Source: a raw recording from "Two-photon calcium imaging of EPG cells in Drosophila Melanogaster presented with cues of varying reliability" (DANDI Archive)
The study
The authors image EPG neurons, the head-direction (compass) cells of the Drosophila central complex, in head-fixed flies walking on an air-supported ball, and ask how cue reliability shapes the head-direction signal and how cues are combined and learned.

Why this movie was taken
It is one of many recordings across flies and cue conditions. Here wind is the only direction cue, in closed loop (it moves with the fly's own turns), after a block pairing stripe and wind. Adult female, 60D05/GCaMP7f; GCaMP7f brightens with calcium, a proxy for activity. The protocerebral bridge runs across the frame; each half maps the full circle of directions. Top: fluorescence, mean of 12 planes. Bottom: rise above each pixel's 20th percentile in the clip, where leftover brain movement also shows. 183 frames over 0-59.5 s, about 0.33 s apart, each averaging 3 volumes; motion-corrected in plane, smoothed, fixed contrast. The clip had the most turning of three random stretches; view rotated, possibly mirrored; scale not recorded. Ball heading, not visible in the frames: nearly constant to about 21 s, turns in both directions about 22-45 s, nearly constant to about 52 s, then a small turn about 54-56 s.

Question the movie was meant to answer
Where is EPG activity in the bridge over time, and does it change in any relation to the fly's turning when wind is the only cue?

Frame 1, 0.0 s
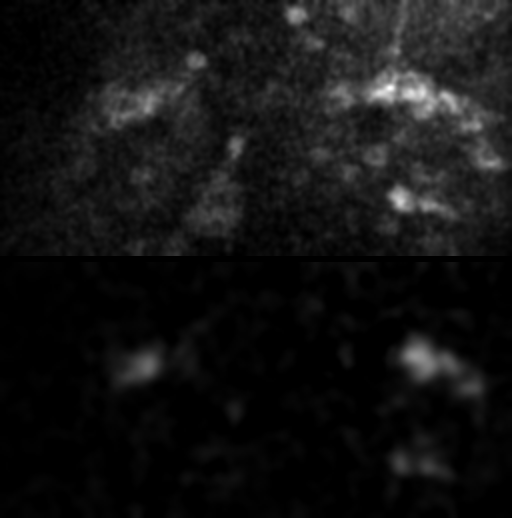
EPG neurons hold the fly's sense of direction as a local patch of activity. From other work, each EPG has dendrites in one wedge of the ring-shaped ellipsoid body and sends an axon to one glomerulus of the protocerebral bridge. Local excitation and broad inhibition allow one bump to survive on the ring, and the projection copies it into both bridge halves. Turning signals shift the bump, while sensory inputs, including wind carried by ring neurons, anchor it. With wind as the only cue, the experiment asks whether the bump still follows the fly's turns.

At the start the compass is active and holds one direction, with GCaMP7f calcium raised in one restricted patch in each half of the bridge, as expected for two copies of a single bump. In the brighter half the rise peaks in the middle of the arch and extends through dimmer, separate glomeruli toward its lateral end; in the other half it is a single weaker patch. The inner bridge is near baseline, consistent with inhibition outside the bump. The unequal brightness may reflect labelling or depth. A smaller active spot below the brighter half is probably other EPG neurites. The ball heading is nearly constant, so the bump should hold still.

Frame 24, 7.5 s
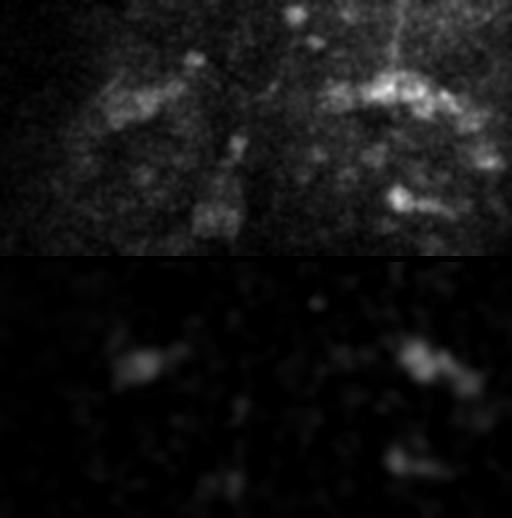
The compass holds its direction: the same mid-arch EPG glomeruli stay active in both halves of the bridge for the full 7.5 s, with no steady drift toward either end, while the ball heading is nearly constant. GCaMP7f signal would fade within a second or so if firing stopped, so these neurons must keep firing, probably sustained by recurrent excitation around the ring. A steady wind direction could also pin the bump. With no turning, these frames cannot separate the two.

Bump strength wavers, with a brief peak near 3.9 s in the brighter half and a slightly weaker patch at the end in the other half, but the changes are no larger than ordinary flicker. The neurites below the brighter half stay active too. One caution on the earlier note: some bright glomeruli just medial to the peak show little rise, which could mean dense labelling or activity too constant to exceed their own baseline, rather than inhibition.

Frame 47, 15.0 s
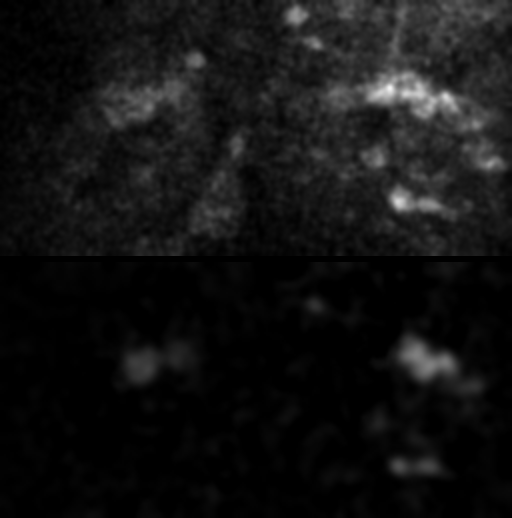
The EPG network still holds one direction: the same mid-arch glomeruli lead the calcium rise in both halves of the bridge throughout, so the bump has now stayed in place for 15 s while the ball heading is nearly constant. The small changes are at its edges. In the brighter half, the lateral tail weakens by 8.8 s and then flickers at a low level. In the other half, a dim shoulder on the medial side comes and goes, and is a separate faint patch at 15.0 s as the main patch weakens.

These changes do not look like a turn of the compass. From known EPG wiring, a rotating bump sweeps both copies the same way across the bridge, whereas here activity leans toward the midline in both halves. Fluctuating firing at the bump's flanks, or slight tissue movement, is more likely. Stability without turning still cannot show whether wind or the ring's own recurrence holds the bump.

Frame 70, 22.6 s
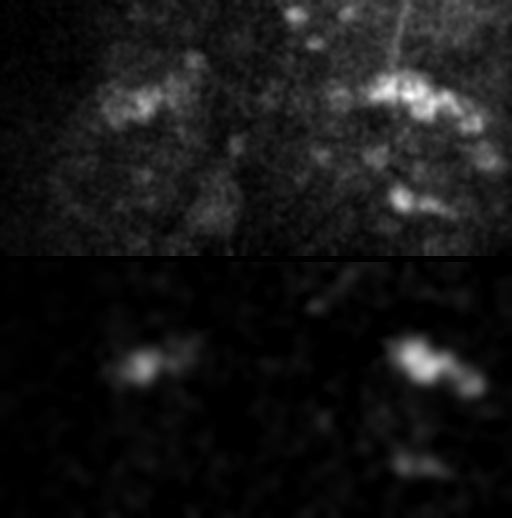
The EPG bump strengthens without clearly moving, just as the ball heading leaves its long steady stretch. Through 21.2 s the same mid-arch glomeruli keep leading in both halves of the bridge at roughly steady strength. By 22.6 s GCaMP7f calcium is distinctly higher in both copies, and in the brighter half the lateral glomeruli rise along with the peak.

In other recordings, EPG activity grows when flies walk or turn, because P-EN neurons that carry turning signals add excitation to the bump and broader arousal may raise gain. That is a likely cause here: firing could rise before the bump has visibly shifted. Brain movement is an alternative, since a background structure near the midline dims at the same time. However, the neurites below the brighter half barely change, so a uniform brightening does not explain it. With one strong frame at turn onset, the link to turning is still tentative.

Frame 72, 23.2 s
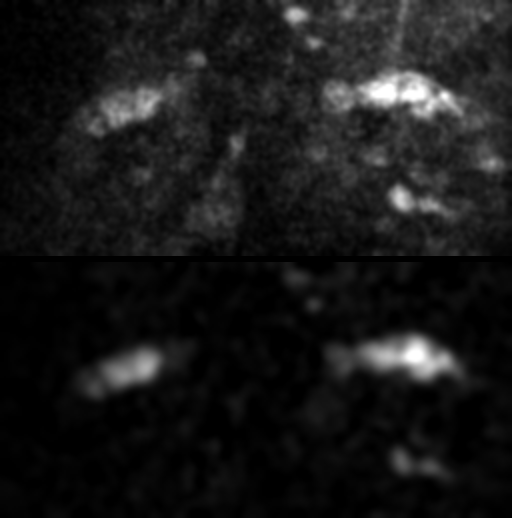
The compass bump now begins to rotate: the EPG calcium rise shifts the same way across the bridge in both halves, the pattern expected when two copies of one bump move together. In the brighter half, activity spreads to more medial glomeruli while the lateral end falls to near baseline by 22.9 s. In the other half, it spreads laterally while the medial shoulder weakens slightly. Both old peaks remain active, so this is a shift of less than a glomerulus, roughly 30°, with widening, not a jump.

The ball is only starting to turn, with a net heading change of under 10° between 22.5 and 24.0 s, so the bump moves further than the recorded turn, unless a quick turn and return fell between the samples. P-EN neurons, known to be more active on one side of the bridge during turns, probably excite one flank while inhibition quiets the other. Pull from the wind, or a slip between compass and heading, could add to it. The neurites below hold their place, so tissue movement alone is unlikely, though it may sharpen the abrupt lateral drop. The 22.6 s lateral rise now looks less like simple gain, since both copies then leaned the opposite way.

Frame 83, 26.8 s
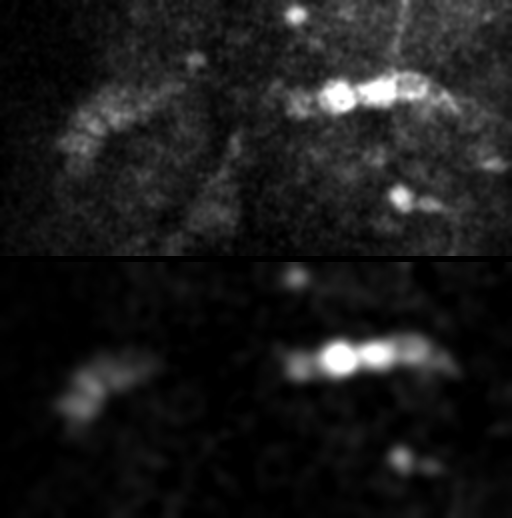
The EPG bump now makes its first large rotation, about two glomeruli in well under a second. Until 25.5 s it moved only slightly: in the brighter half the lead was increasingly shared with the next medial glomerulus. At 26.2 s both copies briefly leaned back, laterally in the brighter half and medially in the other, perhaps a small counter-turn. By 26.8 s a formerly dim medial glomerulus is the most active in the brighter half, while activity in the other half reaches the lateral end. Both copies thus travel the same way across the bridge, as a rotating bump should.

The ball is in its turning period, so P-EN drive probably pushed the bump, with shifting wind an alternative. The dim trail over the old glomeruli may be calcium still clearing. Tissue movement is unlikely, since the neurites below stay in place. One copy brightens as the other dims, so labelling or depth probably differs between glomeruli. Strong recruitment of medial glomeruli makes constant activity there, suggested earlier, less likely.

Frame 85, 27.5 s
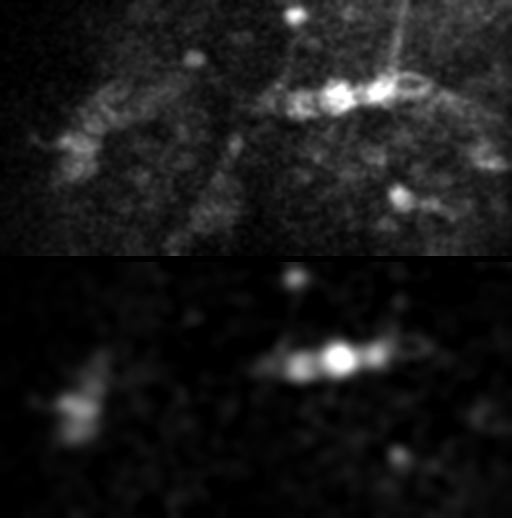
The compass completes the rotation it had begun, and the EPG bump settles about one glomerulus further along as the ball stops turning, with heading equal at 27.0 and 28.5 s. In the brighter half, the medial glomerulus that took the lead still dominates, but the mid-arch glomeruli lateral to it drop steeply by 27.1 s and the next medial one rises, leaving the peak flanked on both sides by 27.5 s. In the other half, activity leaves the medial shoulder and gathers at the lateral end, so both copies still travel the same way.

The old trail fades within about 0.7 s, which supports lingering calcium: those neurons had probably already been silenced by inhibition as P-EN drive, or shifting wind, carried the bump on. The far lateral end of the brighter half brightens faintly, perhaps the bump's leading edge wrapping around the circle. The neurites below the bridge dim along with the mid-arch glomeruli while surrounding tissue hardly changes, so they more likely belong to EPGs that prefer the direction just left than report depth movement.

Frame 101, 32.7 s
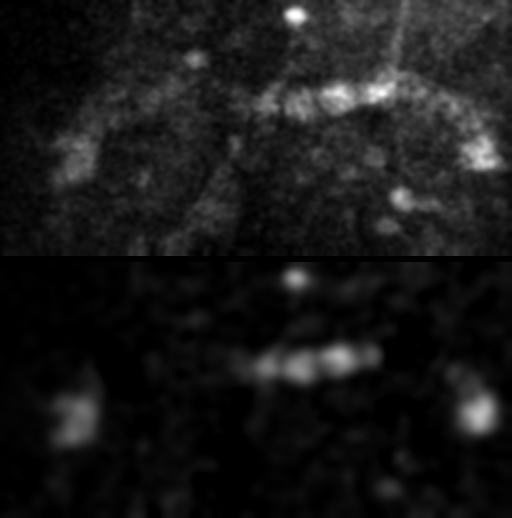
The EPG bump keeps its lead glomerulus for several seconds, then rotates again in the same direction, now around the point where the bridge's map closes on itself. From 27.5 to 31.7 s the same glomerulus leads in the brighter half while its flanks first rock back, then forward, and the other copy gains a little laterally. The ball meanwhile turns about 55° onward between 28.5 and 31.5 s, so the compass at first moves less than the fly.

By 32.7 s that peak has dropped sharply, activity is shared among more medial glomeruli, and EPGs at the far lateral end fire strongly. From known wiring, the two ends of each half represent neighbouring directions, so this is probably one broad bump wrapping around rather than a second bump. The faint lateral rise from 30.1 s fits its leading edge and supports the wrap suggested earlier. The other copy agrees in part: it loses its medial shoulder and gathers laterally, but shows no clear matching rise near the midline, perhaps because labelling is weak there.

The ball turns nearly 40° further between 31.5 and 33.0 s, so P-EN drive probably moved the bump, which here catches up or overshoots; shifting wind is an alternative. Lingering calcium may broaden it.

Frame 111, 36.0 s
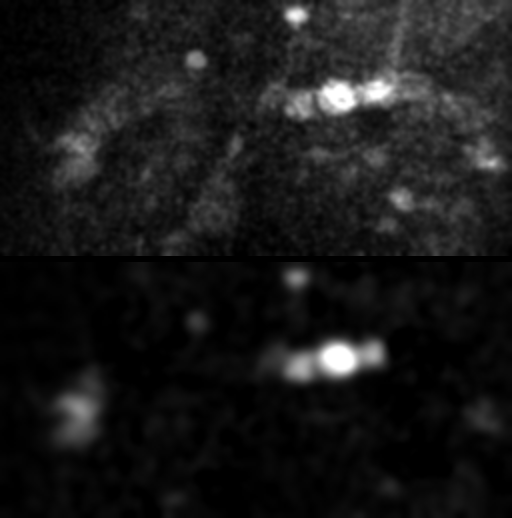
The compass reverses. The EPG bump first holds its wrapped position, then rotates back the way it came. Until 34.3 s the far lateral end of the brighter half stays strongly active alongside several medial glomeruli. This is too long for lingering calcium, so those neurons kept firing. The other half now shows a faint rise near the midline too, as a wrapped copy should.

By 35.0 s the lateral end has dropped steeply and the glomerulus that led before the wrap takes over. By 36.0 s it is slightly stronger still, its lateral neighbour has joined, and the most medial activity has faded. The other copy regains a weak medial shoulder, so both move the same way. The two ends of the brighter half losing activity together supports one wrapped bump rather than two.

The ball turns back about 70° between 33.0 and 36.0 s, so P-EN drive from the opposite turn is a likely cause, with shifting wind an alternative. The sharper peak does not show stronger firing overall: calcium summed across the half stays about the same, and the leading glomerulus is one of the most heavily labelled.

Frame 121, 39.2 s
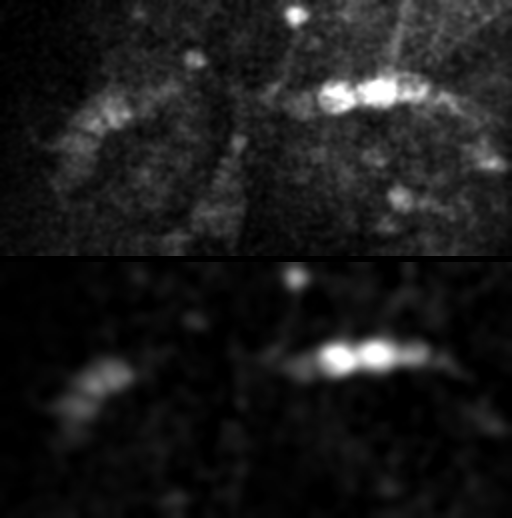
The compass first edges back toward its wrapped position, then swings decisively the other way, resuming the reversal. Up to 37.9 s the EPG bump changes little, as the ball turns back only about 25°. By 38.6 s the leading glomerulus in the brighter half has weakened while its more medial neighbours gain and the far lateral end becomes active again. The two ends rising together, as they earlier fell together, again fits one bump spanning the map's seam. The other copy barely moves, so this drift is modest.

By 39.2 s, within about 0.7 s, the brighter half recruits the next two lateral glomeruli as its medial flank and far lateral end drop. The other copy leaves the lateral end and moves medially by about two glomeruli, its largest shift since 27 s, so both travel the same way across the bridge. The ball turned about 60° in this direction between 37.5 and 39.0 s, so P-EN drive from that turn is the likely cause; shifting wind could also pull the bump. The other copy brightens as it moves but total calcium in the brighter half does not, so the gain may only reflect better-labelled glomeruli rather than added excitation.

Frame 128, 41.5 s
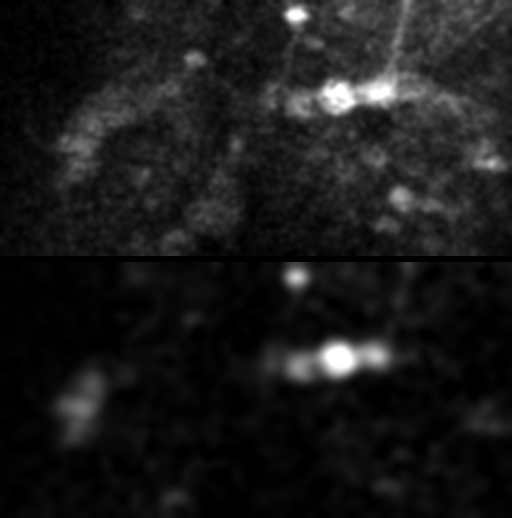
The compass finishes its lateral swing, then turns around again and rotates back toward the map's seam. Through 39.9 s, EPG activity in the brighter half keeps moving laterally into the mid-arch and a faint lateral tail, while the other copy leans medially. By 40.5 s the more medial glomerulus leads again, and by 41.2 s it is much stronger while the lateral tail has nearly gone. By 41.5 s the next medial glomerulus is rising, and the other copy has lost its medial part and gathered at the lateral end.

The net return from 39.9 s is about one and a half glomeruli, roughly 70° if eight glomeruli span the circle. Slow calcium clearance could explain the fading tail, but the medial rise needs renewed firing. The ball makes a matching reversal, still drifting about 10° the old way from 39.0 to 40.5 s and then turning nearly 80° back by 42.0 s. Opposite-turn P-EN drive, with inhibition silencing the trailing flank, is therefore probable; shifting wind could contribute.

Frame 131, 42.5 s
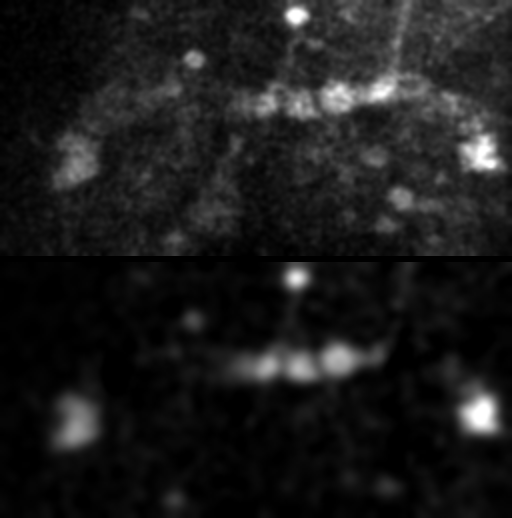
The compass carries its return rotation on across the map's seam, and quickly. The EPG bump barely moves until 41.8 s. By 42.2 s EPGs at the far lateral end of the brighter half begin to fire, along with those in the most medial glomeruli, while the old peak is still strong. By 42.5 s that peak has dropped steeply and the far lateral end is the most active site. The other copy has lost its medial part and concentrated at its lateral tip, so both travel the same way.

This repeats the wrap at 32.7 s, but with the lateral end now leading, which strengthens the case for one bump crossing the seam. The ball has just made a large turn in this direction, so P-EN drive probably advanced the bump, with shifting wind an alternative. The medial glomeruli left active may combine a broad bump with calcium still clearing. The other half shows only a faint rise near the midline, but a round, cell-body-like spot beside it brightens, as it did at the previous crossing. While the bridge changes, the surrounding tissue keeps its brightness, so this spot is more likely an EPG soma tuned to the seam direction than a sign of depth movement.

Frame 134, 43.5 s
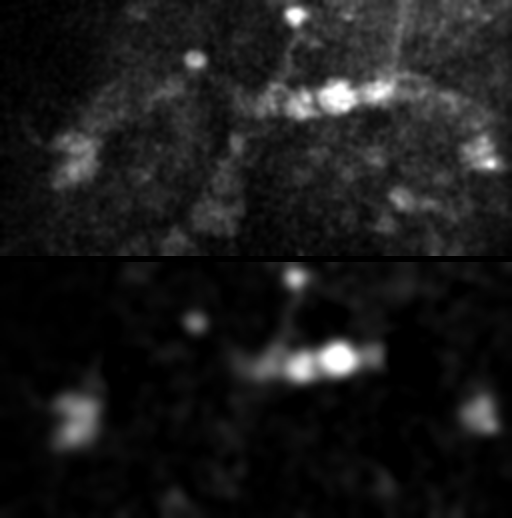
The compass advances slightly further onto the map's seam, then reverses within about a third of a second. At 42.8 s EPGs at the far lateral end of the brighter half still dominate, while the old peak glomerulus dims below its medial neighbours. By 43.2 s that glomerulus has rebounded to become the strongest site, and the lateral end has dropped steeply. By 43.5 s the most medial activity has also weakened, and the other copy has regained part of its medial shoulder, so both move back the same way.

The rebound needs renewed firing; slow calcium clearance can explain only the dim activity left at the lateral end. Losing activity at both ends of the brighter half as the middle recovers again fits one bump leaving the seam. The ball's heading has also turned back slightly by 43.5 s, so P-EN drive from an opposite turn is probable, with inhibition quieting the trailing side, though shifting wind could contribute. The cell-body-like spot near the midline of the other half goes on brightening to 43.5 s, later than the bridge itself, as slower calcium in a soma tuned to the seam would do. Depth movement could not explain the opposite changes within one half.

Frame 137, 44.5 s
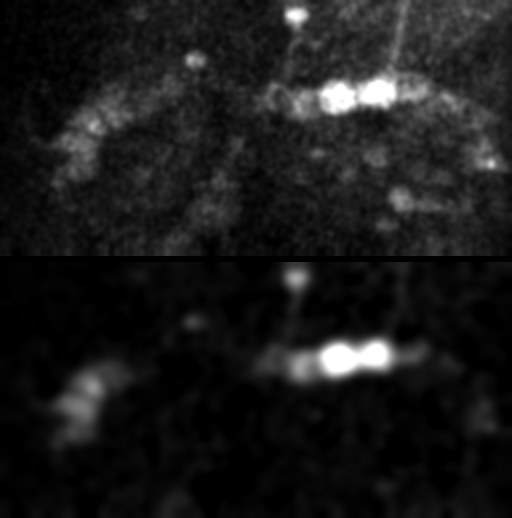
The compass carries on with its reversal away from the map's seam, slowly at first and then quickly. Until 43.8 s the EPG bump in the brighter half shifts little while the far lateral end keeps fading, reaching near baseline by 44.5 s, a gradual decay that fits calcium clearing after firing stops. From 44.1 s the glomerulus just lateral to the peak rises steeply, with a faint tail beyond by 44.5 s, while the medial neighbour dims. The other copy spreads medially from its lateral end, so both travel the same way, by a glomerulus or slightly more.

The ball turns back about 80° between 43.5 and 45.0 s, its largest turn in this direction, so P-EN drive is probably adding excitation to the bump's leading flank; shifting wind could also pull it. Total calcium rises by about a quarter in the other copy but hardly at all in the brighter half, so this is mainly a change of place rather than of strength. The fine process joining the bridge near the newly active glomerulus brightens too, perhaps as a neurite of those EPGs.

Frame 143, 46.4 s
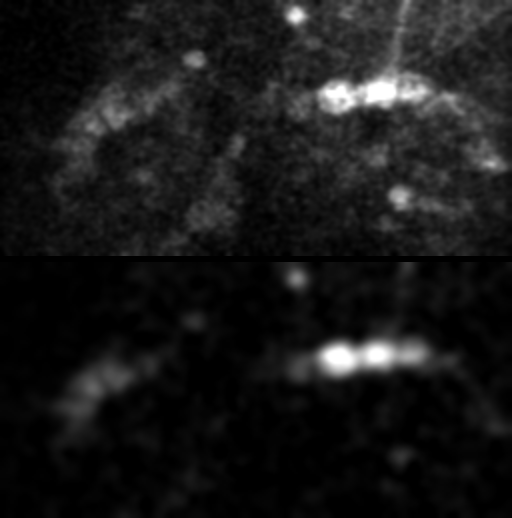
The compass finishes its swing away from the map's seam and then holds direction as the fly's turning ends. Most of the movement is over by 44.8 s: in the brighter half, EPGs in the next glomerulus lateral to the leading pair fire more while the medial neighbour dims, and the other copy leans medially, so both again travel the same way. From 45.1 s the same pair leads, the medial member slightly ahead from 45.4 s, and the small changes in the flanks are no larger than flicker.

The bump also weakens gradually, with the other copy clearly dimmer by 46.4 s, while staying in place. The ball heading becomes nearly constant at about 45 s, so the likely cause is that P-EN drive fades and recurrent excitation alone, or a now steady wind, holds the bump. This is the counterpart of the strengthening at turn onset at 22.6 s and supports that link, though lower arousal or a slight depth change could also dim it.

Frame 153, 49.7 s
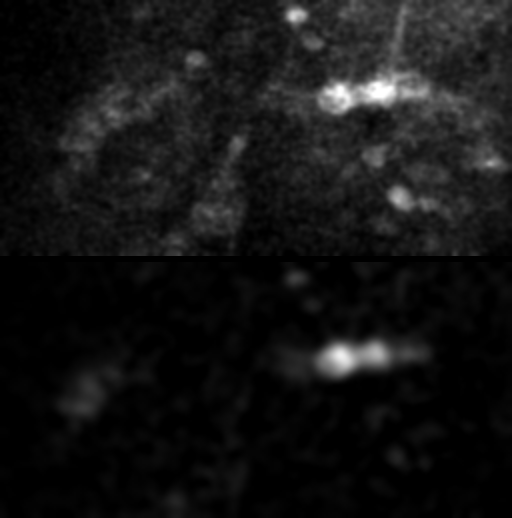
The compass still roughly holds its direction, but the EPG bump keeps weakening while the ball heading is constant. In the brighter half the same pair of glomeruli leads throughout. Its lateral member weakens first, by 47.1-48.1 s, along with the flank beyond it, so the medial member leads more clearly. By 49.7 s both are distinctly dimmer. The other copy fades too, losing its medial part until only a faint lateral patch remains. Each half has lost about a third of its calcium signal since 46.4 s.

Both copies therefore lean slightly toward the map's seam, by less than half a glomerulus. This could be a small drift of the compass without turning, which wind is not preventing, or simply the weaker flank falling below detection.

The decline lasts for seconds, too long to be calcium clearance alone, so EPG firing probably falls as turning-related P-EN drive and arousal fade, while recurrent excitation or steady wind keeps the bump near its place. The cell-body-like structure above the bridge that had grown with medial activity fades alongside the bump, and the surrounding tissue keeps its brightness, so depth movement is a weak explanation, although a smaller spot next to it does become slightly clearer.

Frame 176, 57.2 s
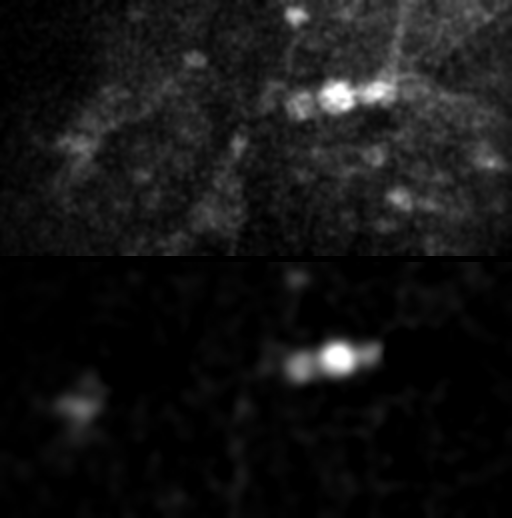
The compass stays weak and nearly still until the fly makes its small turn, then the EPG bump strengthens and shifts slightly toward the map's seam. Through 53.6 s the same medial glomerulus leads in the brighter half, while its lateral partner keeps fading and the flank beyond falls to baseline.

By 54.6 s, as the ball turns, calcium rises in both copies and the next medial glomerulus in the brighter half is recruited. By 55.9 s the lateral partner has dropped again while the medial recruit stays active, and the other copy gathers at its lateral end. Both lean the same way, by less than a glomerulus, and hold there at 57.2 s.

This is another strengthening with turning, so P-EN drive and arousal are likely causes, though shifting wind could help move the bump. The cell-body-like structure above the bridge stays visible as the bump recovers, so a depth change is a weaker explanation for the earlier dimming.

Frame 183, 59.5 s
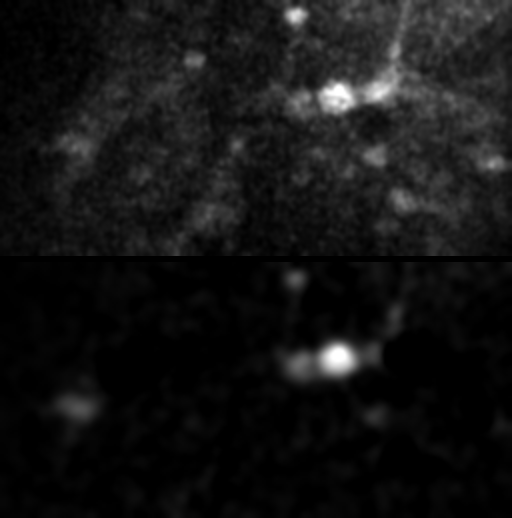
The compass holds its new direction after the small turn, and the EPG bump weakens slightly without moving to another glomerulus. The same glomerulus leads in the brighter half throughout, while its medial neighbour dims by 58.8 s and the other copy fades in place at its lateral end. The flanks thus lose more calcium than the peak, a milder repeat of the fading after 45 s, with turning-related P-EN drive and arousal probably subsiding while recurrent excitation or steady wind holds the bump. In the last frame a fine process above the bridge and a spot below it become clearer, so a slight depth change may add to the dimming.

Across the movie, the bump stays put or drifts only slowly during steady heading and shifts and reverses with the ball's turns. The same glomerulus leads now, at a heading of about 67°, as at 27-28.5 s, when the heading was about 72°, so the compass returned to nearly the same place after 30 s of turning back and forth. It also strengthens when turning starts after rest. This fits a working compass with wind as the only direction cue. It does not show that wind anchors it, since self-motion signals could also produce these movements.

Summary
EPG neurons encode heading as a bump of activity that, from other work, circulates on the ellipsoid body and is copied into both bridge halves (PMC9477501). Recurrent excitation and broad inhibition sustain it, turn-sensitive P-EN neurons probably move it, and sensory cues anchor it. Here both copies held the mid-arch glomeruli from 0 to about 21 s, then strengthened from 22.2 s and began shifting together by 22.9 s. The bump rotated quickly at 26.8-27.5 s and reached the map's seam by 32.7 s, where EPGs at both ends of the brighter half were active. It reversed by 36.0 s, edged back, swung away at 39.2 s, returned to the seam at 42.5 s and left it again at 43.2-44.8 s. After 45 s it nearly held its position while weakening, drifting slowly toward the seam, then strengthened and shifted slightly at 54.3-55.9 s. By 59.5 s it was narrow and two to three glomeruli from where it started, with both copies displaced the same way across the bridge.

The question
Largely answered. EPG activity is mid-arch in both halves until about 21 s, then shifts repeatedly around the map's seam, and is finally more medial in the brighter half and lateral in the other. Its position follows the ball: the bump's decoded direction and the heading rise and fall together (correlation about 0.93 over the clip), the bump moves in the direction the turn predicts in 13 of 15 intervals of clear turning, and every large reversal has a matching reversal of the ball. The bump moves about 1.1-1.4° per degree turned, depending on how glomeruli are weighted. The match is not exact: the bump jumped ahead by roughly 25-45° early in the first turns, lagged at 28.5-32 s, and drifted about 25° over 45-52 s without turning. Heading samples 1.5 s apart are too sparse to measure the delay. With a stripe as the only cue, the same fly's bump follows turns at least as well (correlation 0.98). None of this shows that wind anchors the compass, because self-motion signals alone could move the bump. Comparisons with no wind or an imposed wind jump are needed.

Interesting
1. Structures outside the bridge behave as if tuned to direction. The neurites below follow the mid-arch glomeruli, both here and in the same fly's stripe recording; a cell-body-like spot beside the midline follows the glomeruli near the seam, also in both; and another above the bridge, joined to it by a fine process, brightens with the medial glomeruli. Surrounding tissue stays steady. These are probably EPG somata and neurites, so they are poor references for tissue movement. Fairly sure; single-cell labelling or a calcium-independent marker would test it.

2. Bump strength is lowest at rest, rises about two- to threefold as turning starts, and fades over several seconds once it stops (half-time about 4-6 s at 45-53 s). The low, steady strength of the first 21 s is probably the rested level. The same fade follows turning in the same fly with a stripe and in another fly with wind, so slow drift in depth is an unlikely cause. In other work the bump grows with rotational speed (PMC9729112) and is weaker when P-EN output is blocked (PMC5440168). Moderately sure, since glomeruli differ in labelling; regress strength on forward and turning speed with a reference fluorophore.

3. The two copies differ in strength, and in the dimmer half the wrap appears near the midline only as a faint rise at 33-34 s and 42.5-43 s. Uneven labelling or depth is likelier than unequal firing; moderately sure. Compare with a uniform EPG label and other flies.

